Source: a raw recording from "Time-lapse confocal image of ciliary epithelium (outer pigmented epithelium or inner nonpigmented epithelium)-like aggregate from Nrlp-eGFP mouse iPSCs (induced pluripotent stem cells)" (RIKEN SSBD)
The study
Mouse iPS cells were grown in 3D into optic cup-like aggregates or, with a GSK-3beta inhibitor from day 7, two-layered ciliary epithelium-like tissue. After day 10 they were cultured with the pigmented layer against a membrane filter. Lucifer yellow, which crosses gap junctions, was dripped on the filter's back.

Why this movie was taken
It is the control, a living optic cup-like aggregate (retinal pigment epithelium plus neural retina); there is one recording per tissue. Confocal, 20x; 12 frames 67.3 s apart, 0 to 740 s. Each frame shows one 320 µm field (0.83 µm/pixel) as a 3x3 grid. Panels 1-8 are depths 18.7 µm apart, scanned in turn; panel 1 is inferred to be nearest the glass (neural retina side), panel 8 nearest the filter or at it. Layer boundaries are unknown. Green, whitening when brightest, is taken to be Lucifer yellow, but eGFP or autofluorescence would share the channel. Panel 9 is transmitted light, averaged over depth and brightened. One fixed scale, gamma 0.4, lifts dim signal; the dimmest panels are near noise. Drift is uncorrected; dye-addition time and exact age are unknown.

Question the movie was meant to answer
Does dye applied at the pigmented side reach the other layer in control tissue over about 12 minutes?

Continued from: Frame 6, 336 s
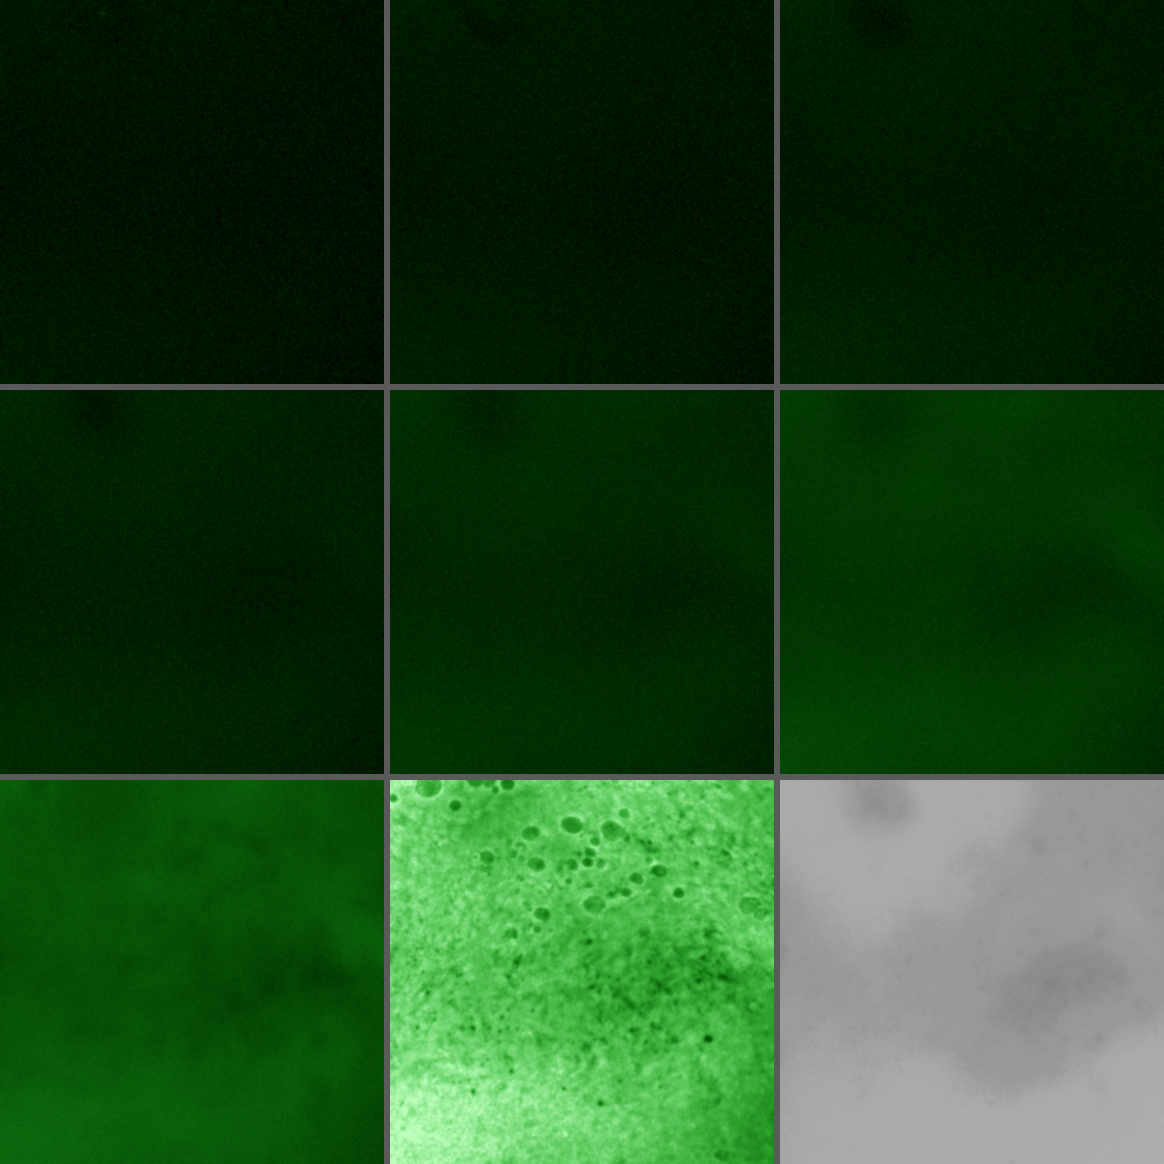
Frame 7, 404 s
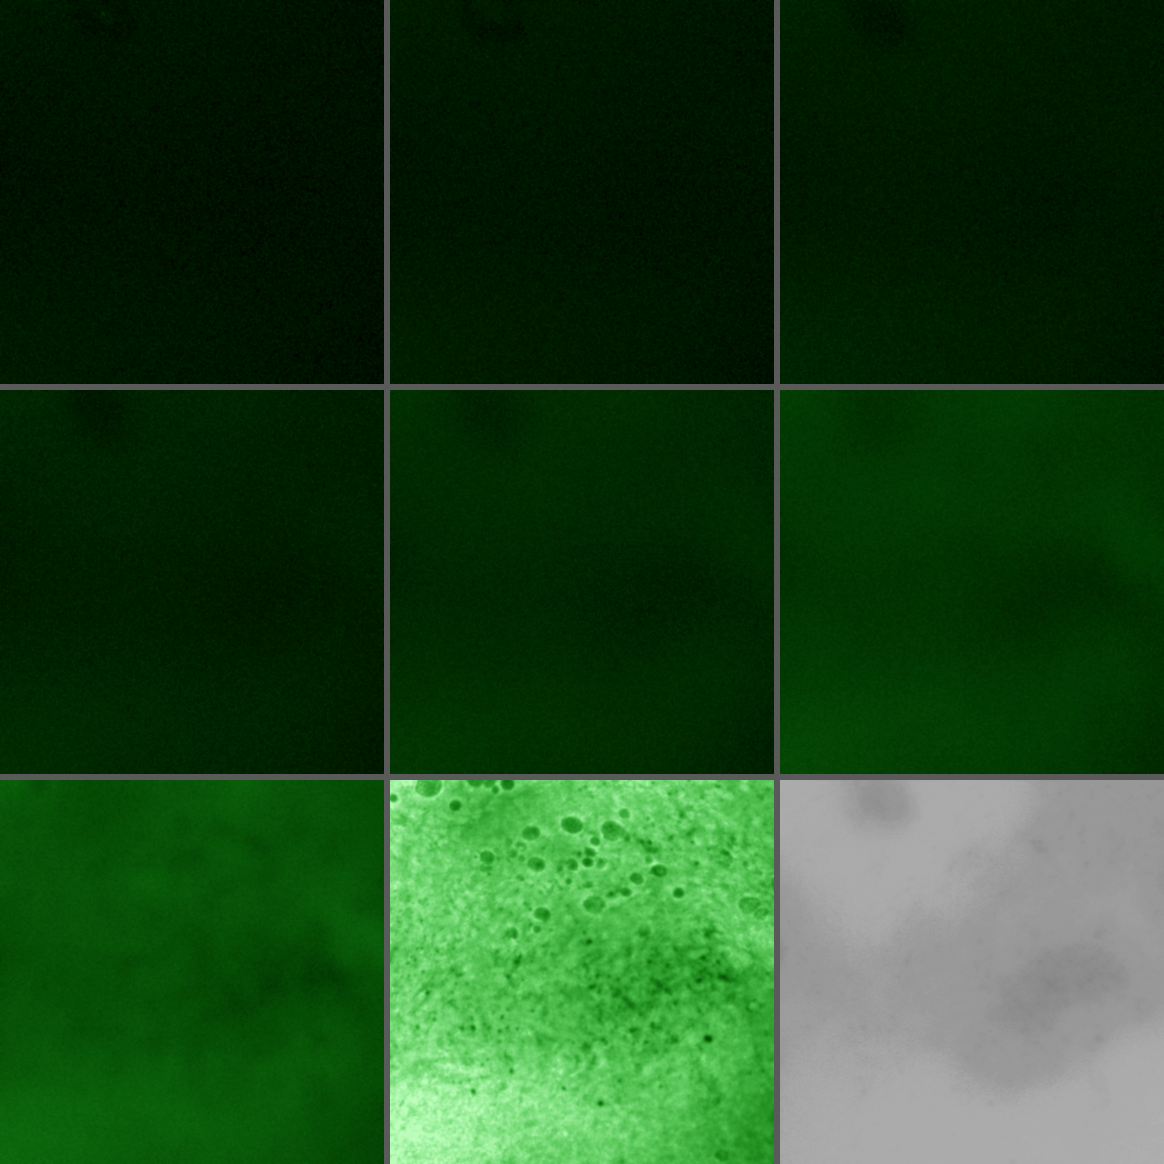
The control tissue again shows no detectable dye transfer to the retinal side, now more than five minutes after the first complete stack with dye. The faint gradient beyond the filter side has not risen, and no cell outlines appear toward the glass.

The filter side itself changes in one small place. Beside the pair of rounded bodies, a patch of roughly 60–110 µm², about the size of one cell, brightens by some 11% within a single interval, while the plane as a whole rises by less than 2%. It lies close to the strip that brightened at 202 s. A step this abrupt and local would suit one pigment-side cell losing its seal and admitting dye, or dye breaking into a small pocket between tissue and filter; no membrane outline separates these. Pigment cells elsewhere can also take in Lucifer yellow slowly by fluid-phase endocytosis, but that should give scattered bright points that build gradually, which are not seen. The patch is the best hint so far that dye can enter new places on the pigmented side, yet it does not show that cells with intact membranes have been loaded, the step that coupling depends on.

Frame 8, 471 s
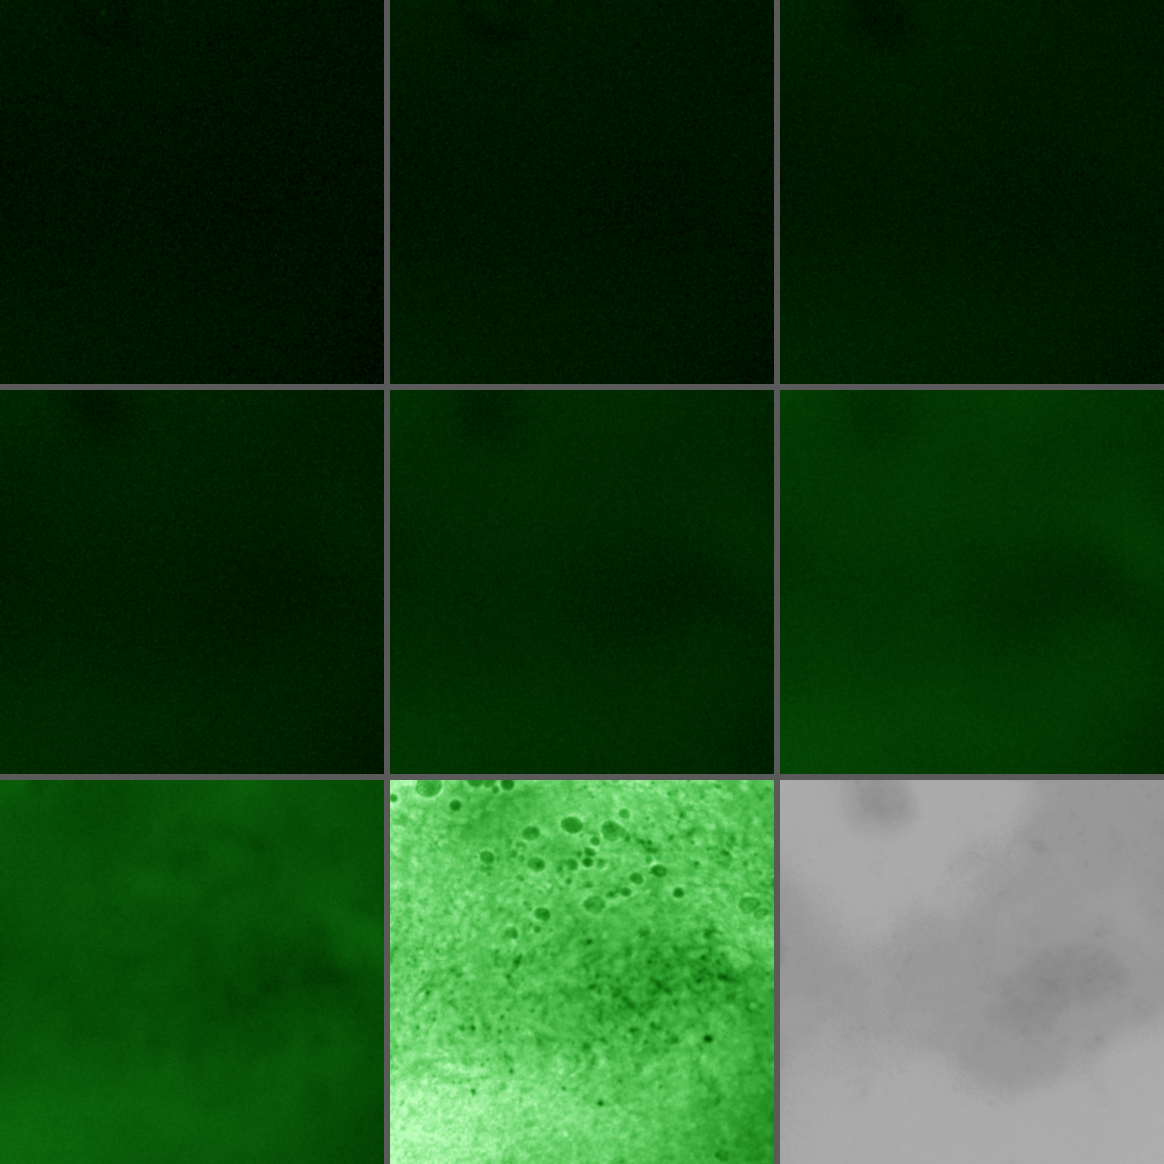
The control tissue shows no detectable dye transfer, now more than six and a half minutes after the first complete stack with dye. The outline-free gradient still falls steeply away from the filter side, planes nearest the glass stay near noise, and the rounded bodies and dark specks remain in place. The cell-sized patch that brightened at the filter side over the previous interval keeps its extra brightness without spreading to its neighbours. Whatever admitted dye there has stayed open, but gives no sign of passing it on.

What absence of transfer means also depends on the tissue's age. Transient gap junctions between pigment epithelium and neural retina have been reported in embryonic optic cups of some vertebrates, and are largely lost as the layers mature. If the pigmented cells did take up dye, these layers would probably be past that stage, or coupled too weakly to detect. With loading still unproven and age unknown, the movie cannot decide this.

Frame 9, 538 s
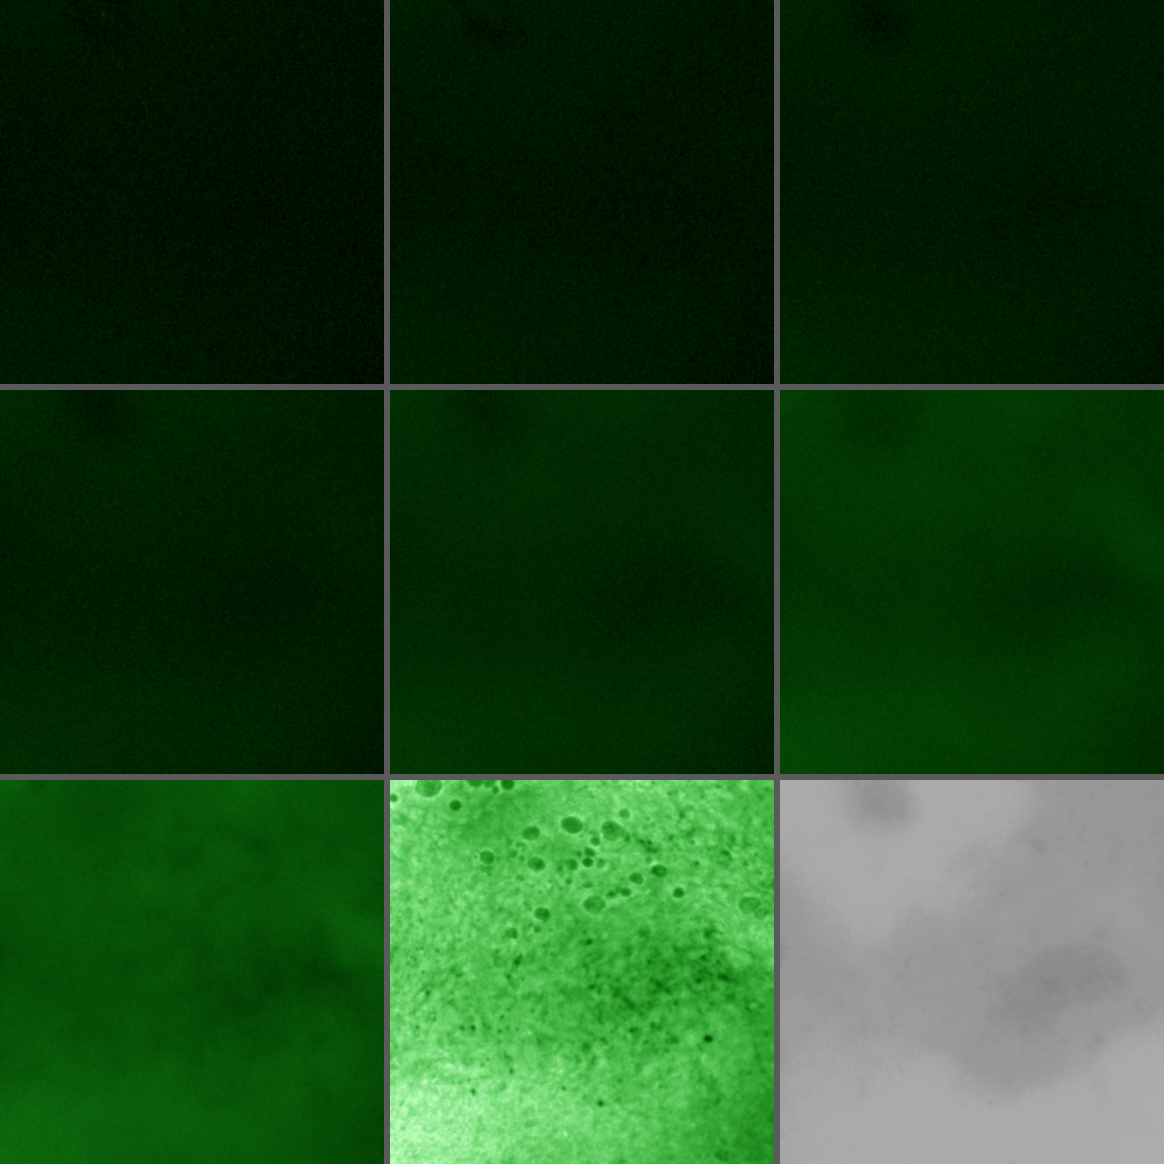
The control tissue shows no detectable dye transfer over this interval, nearly eight minutes after the first complete stack with dye. The filter-side plane dims by a further 4%, now about a fifth below its level at 67 s, while the haze beyond it has lost only about 3–6% and keeps its steep, outline-free fall with depth. The dye in focus is probably bleaching, diluting or drifting slightly out of the plane, but most of it remains, so exhaustion is unlikely to explain the lack of transfer. Against this fall, a small area below the pair of rounded bodies holds its brightness, another hint of very local dye entry at the filter side.

Pigment affects the two layers differently. Melanin absorbs both the exciting light and Lucifer yellow's emission, so it could hide modest filling in pigmented cells. Neural retina cells normally lack melanin, so dye accumulating in them should be easier to see, unless it is too dilute or lies behind light-scattering tissue. The missing signal on the presumed retinal side is thus stronger evidence than the missing signal in pigmented cells, but it still cannot distinguish uncoupled layers from a pigmented layer that never loaded.

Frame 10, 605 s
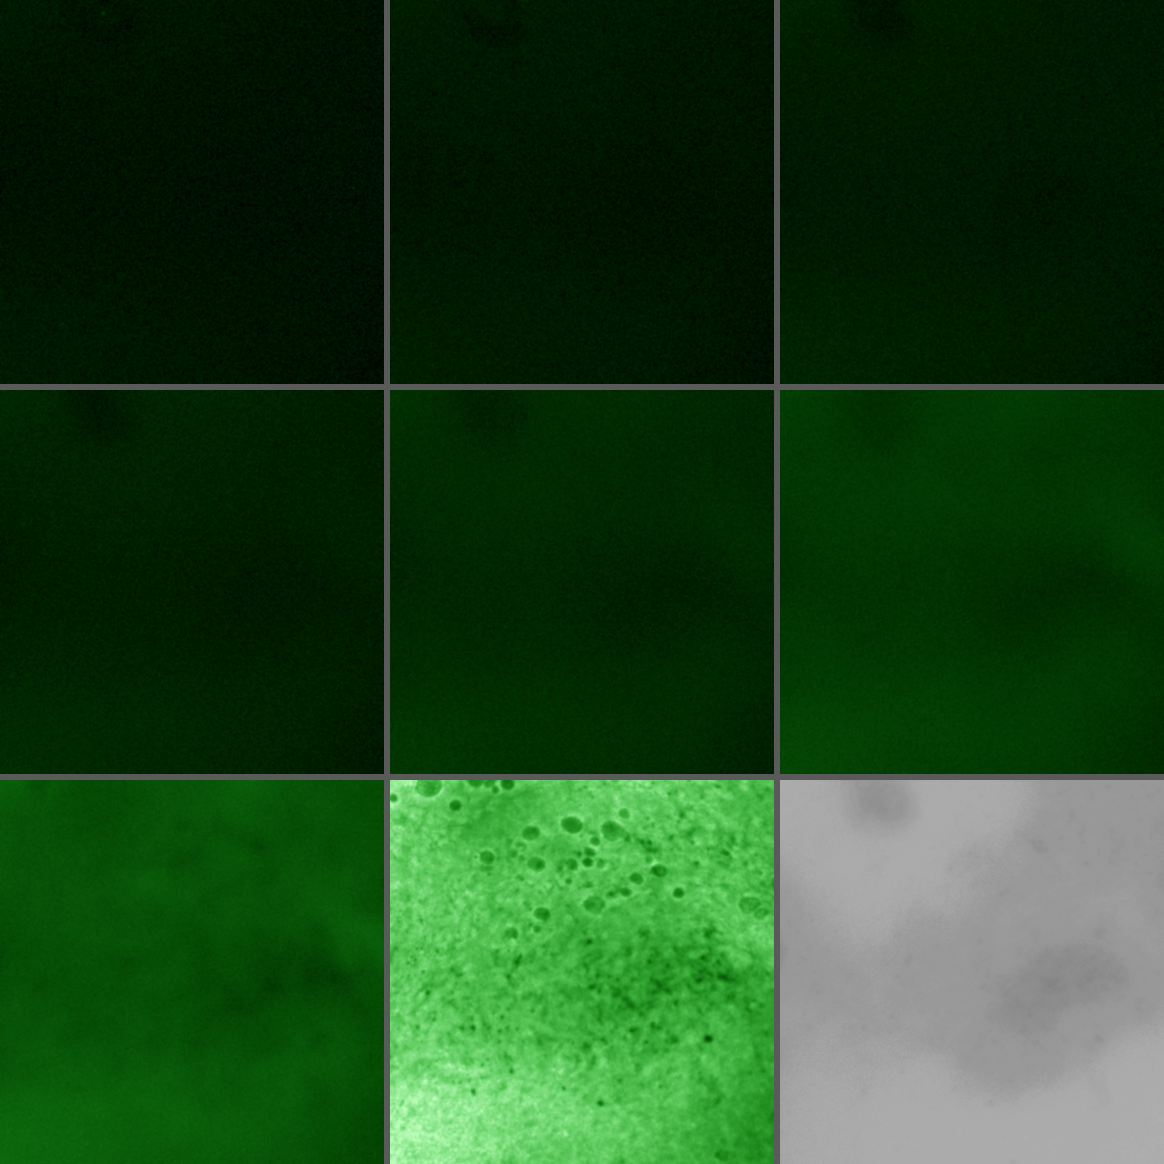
The control tissue shows no detectable dye transfer over this interval, now about nine minutes after the first complete stack with dye. The haze keeps its steep, outline-free fall from the filter side, and the rounded bodies and dark specks stay in place without filling. Beside the pair of bodies, the small area at the filter side that has resisted the general dimming gains a little more on its surroundings, but the gain stays local.

The retinal side shows no layer of reporter-bright cells. In mice, Nrl switches on as newly born rods leave the cell cycle, so these cells may be too young to have made rods, or may hold too little eGFP to detect at these settings. The one compact signal near the glass, the bright core of the small dense body, was present before the haze and has stayed steady; it could be a little eGFP or autofluorescence, and should not be mistaken for dye. Elsewhere, reporter fluorescence is unlikely to be mimicking or hiding dye-filled cells. A pre-rod stage would make early, transient coupling between the layers more plausible, so the lack of transfer could not simply be put down to maturity. This is only a weak clue to age, and dye loading of pigmented cells is still unproven.

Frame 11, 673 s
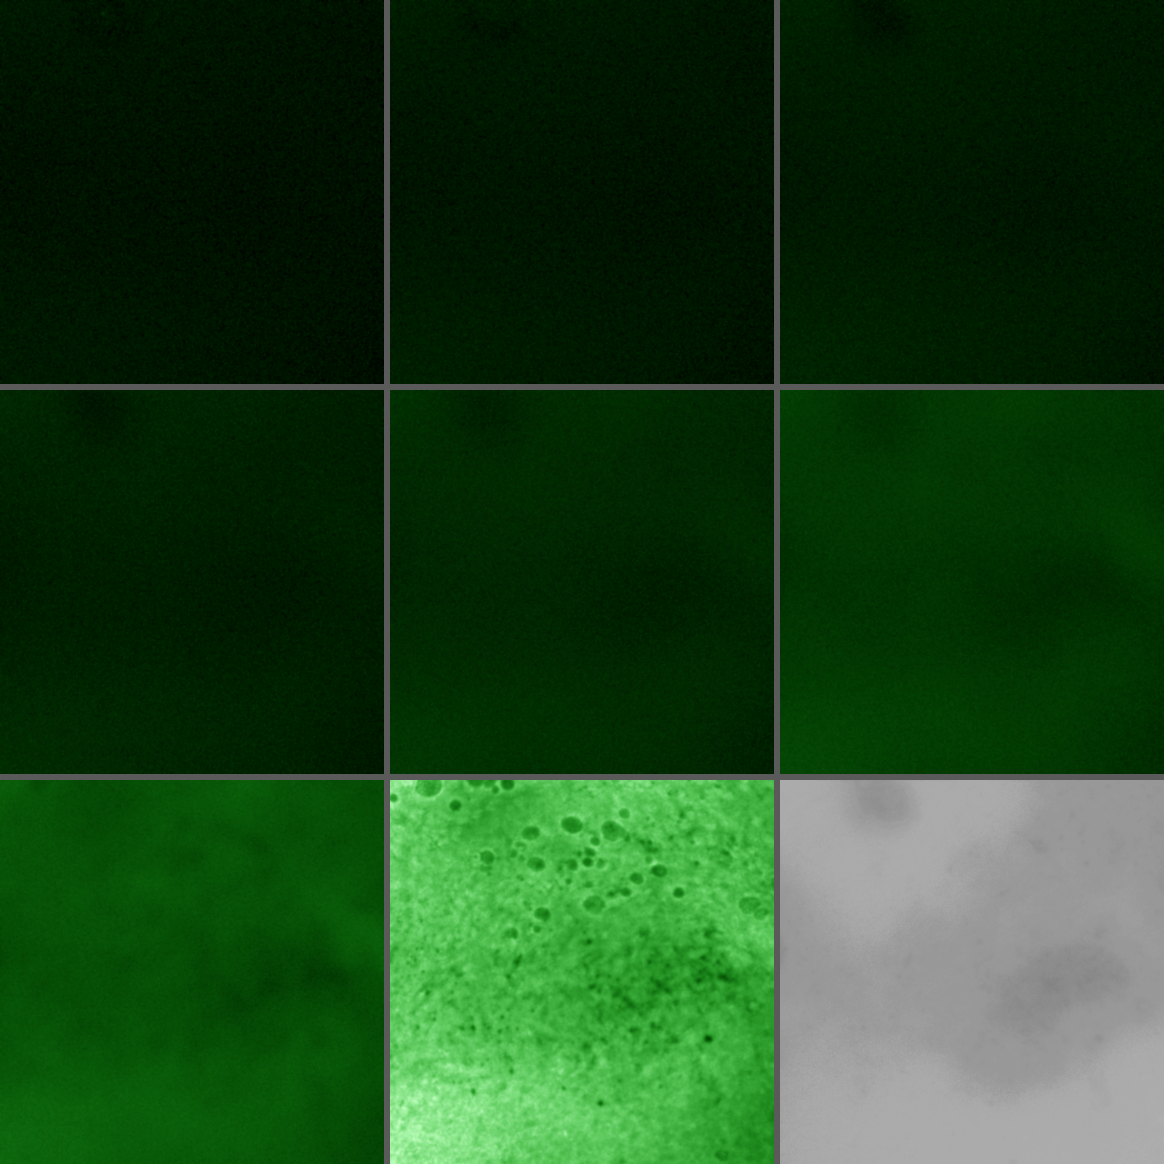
The control tissue shows no detectable dye transfer over this interval, now about ten minutes after the first complete stack with dye. The filter-side plane dims by another 5%, while the haze loses about 1% or less and still falls steeply away from it without cell outlines. The rounded bodies and dark specks neither fill nor move.

Even with well-loaded pigmented cells, this result would speak only to junctions that pass Lucifer yellow. Connexin 43, thought to help join the two layers of the ciliary epithelium, passes it between cultured cells (PMC3759747). In the retina, by contrast, Lucifer yellow has revealed only exceptionally conductive junctions, such as those of horizontal cells, and missed low-conductance ones (PMC11182087). Neural progenitors can also be coupled to one another, so a slow trickle of dye could be diluted among many cells and stay below detection. The tissue therefore shows no sign of a strong, dye-permeable link between its layers, but weak or ion-only coupling remains possible.

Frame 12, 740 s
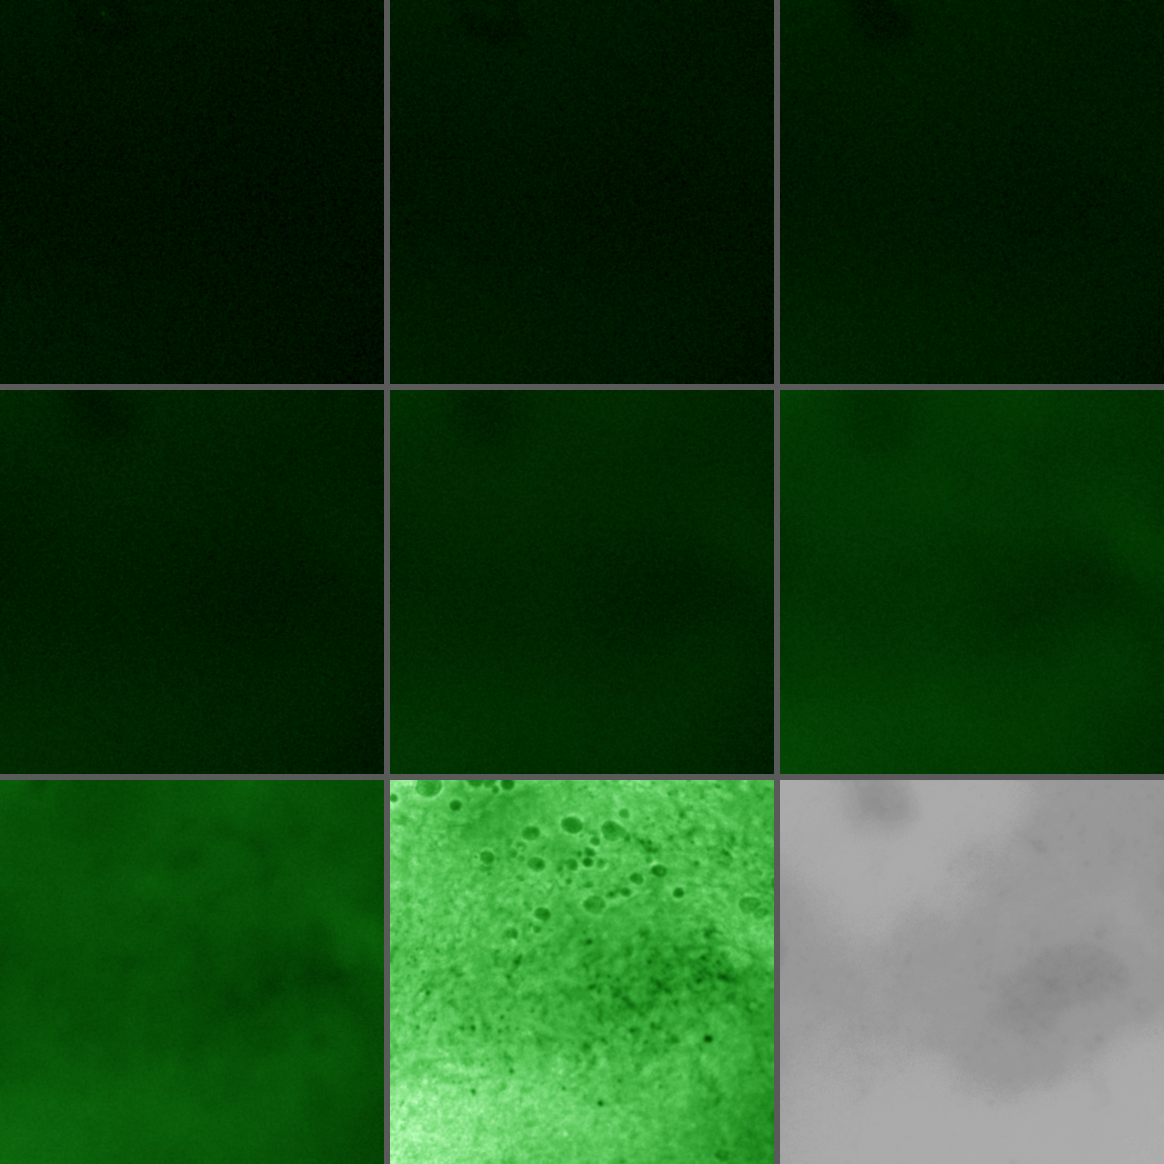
The control tissue ends the recording with no detectable dye transfer, about eleven minutes after the first complete stack with dye. Lucifer yellow still appears confined to the filter side; the outline-free haze falls steeply with depth as before, planes nearest the glass remain near noise, and the rounded bodies stay dark and in place.

Separate layers would suit an optic cup. In the eye, pigment epithelium and neural retina exchange ions and nutrients mainly through membrane transporters and the fluid between them, whereas the ciliary layers share cytoplasmic solutes through gap junctions to secrete aqueous humour. This tissue shows no sign of that ciliary-type link.

The movie therefore answers its question with "no visible transfer", but cannot say whether junctions were missing or the pigmented cells never loaded. If ciliary epithelium-like tissue passed dye under the same loading, that would favour missing coupling, though one recording per tissue leaves variation between aggregates untested.

